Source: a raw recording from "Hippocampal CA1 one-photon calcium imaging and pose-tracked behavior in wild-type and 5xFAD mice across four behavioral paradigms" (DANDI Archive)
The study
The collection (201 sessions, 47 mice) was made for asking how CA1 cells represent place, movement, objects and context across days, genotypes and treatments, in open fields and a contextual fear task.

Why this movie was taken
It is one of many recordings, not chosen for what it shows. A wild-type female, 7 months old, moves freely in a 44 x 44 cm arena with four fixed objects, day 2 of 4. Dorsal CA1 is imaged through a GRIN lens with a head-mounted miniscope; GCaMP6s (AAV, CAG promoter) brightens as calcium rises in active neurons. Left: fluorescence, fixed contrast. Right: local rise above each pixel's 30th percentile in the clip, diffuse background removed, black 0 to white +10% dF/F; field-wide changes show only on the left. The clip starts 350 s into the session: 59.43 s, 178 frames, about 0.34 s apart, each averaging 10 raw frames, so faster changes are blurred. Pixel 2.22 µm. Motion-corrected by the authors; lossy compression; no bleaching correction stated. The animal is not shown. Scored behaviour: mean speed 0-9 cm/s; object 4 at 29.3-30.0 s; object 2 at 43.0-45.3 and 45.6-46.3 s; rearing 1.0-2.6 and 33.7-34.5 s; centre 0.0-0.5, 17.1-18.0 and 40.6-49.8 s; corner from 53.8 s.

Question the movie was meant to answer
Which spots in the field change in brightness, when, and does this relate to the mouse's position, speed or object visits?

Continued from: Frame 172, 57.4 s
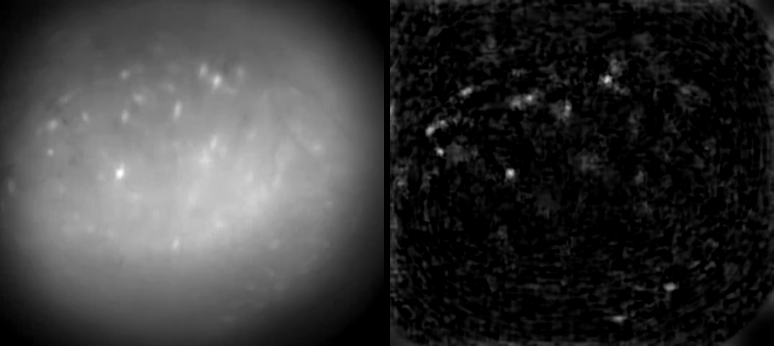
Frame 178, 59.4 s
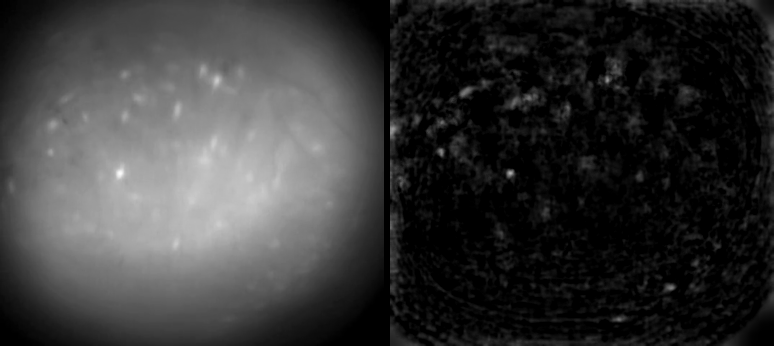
CA1 looks quieter as the mouse stays nearly motionless in the corner (about 1 cm/s), but not every dimming cell has stopped firing. The outer side-margin soma fades to a remnant, with a raw contrast of about a quarter of its peak, as expected from ended drive and calcium clearance. The soma across the field drops to about half its earlier local signal, yet its contrast against its own surroundings is almost unchanged at about 35%, as is that of the soma brightest in the raw view. Their fading therefore mostly follows the whole field, whose haze falls to its lowest level of the clip as movement stops. The elongated inward sources dim more gradually. The small side-margin soma outlasts the remnants beside it, so the decline is not uniform. A far-margin spot fades and partly returns, which is too weak to call renewed firing, and no new cell is convincingly recruited.

Across the clip, many rises precede or outlast scored behaviours, so object contact or rearing alone cannot explain the turnover. The field-wide haze follows running speed, but single cells do not share one speed response; testing place coding needs repeated visits.

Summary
CA1 works here as a sheet of cells that are mostly quiet, with a small active subset whose membership changes within seconds. Firing admits calcium, and GCaMP6s reports it with a quick rise and slow decay. One soma held a steady signal for 12 s while the mouse stood almost still, mostly by the wall, then declined as it began to run, halving by 17-19 s. Local groups followed: somata and a neighbour a second later at 20-22 s, sources at 24-26 s, and side-margin cells at 27.5-29.9 s. One spot lit at 24.2 and again at 28.2 s, and probably also at 16.8 s. An adjacent pair near the lens margin built up from about 29 s. A margin source flared at 35.2 s, a side-margin chain was recruited from 45.3 s, and an outer soma fired from 50.4 s and declined from about 53.7 s. At the end most local signals were weak, partly because the whole field dimmed.

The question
Partly answered. The movie shows which spots change and when: compare 0.0, 14.8, 34.9, 48.3 and 59.4 s. Object contact and rearing do not explain the turnover: side-margin cells rose before the object 4 visit (29.3 s), chain cells started after object 2 contact ended (46.3 s), and inward cells ramped before rearing (33.7 s). Position remains possible: the outer soma rose and held its plateau within one stretch of wall (49.8-53.8 s), but this is one visit. The raw haze followed running speed (rank correlation 0.67 over 2 s bins, borderline in this clip alone), and did so in four other clips of moving mice (0.43-0.81), while it varied by only about 1% in a motionless mouse. The total area of active spots followed speed less clearly (0.46), so the speed link is firm for the haze, not for single cells.

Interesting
1. One soma stayed active for 12 s near standstill and tapered when running began. It could be a place cell whose field the mouse was sitting in, since CA1 cells can keep encoding location during immobility [PMC13400744], or an interneuron or cell favouring immobility. Persistence is certain; its cause is not. Repeated stops elsewhere and interneuron labelling would separate these.

2. Nearby cells often switched on in sequence (20-22 s, 45.3-50.7 s). Local shared input is possible, but two-photon work in freely moving mice found no link between place-field position and anatomical proximity [PMC12933062], so scattered light and chance deserve weight. Confidence is moderate for the order and low for clustering. Source extraction and shuffled cell positions would test it.

3. The haze rises with running. Blood flow in CA regions also surges after running [PMC7713412], but blood absorbs light [PMC12119086], so added blood should darken the field, not brighten it. Neuropil calcium is therefore the likelier source, with focus possible; cells did not shift sideways. Very bright somata share this haze in the local-rise view, so their late fading is partly shared dimming. A calcium-insensitive fluorophore would test this.

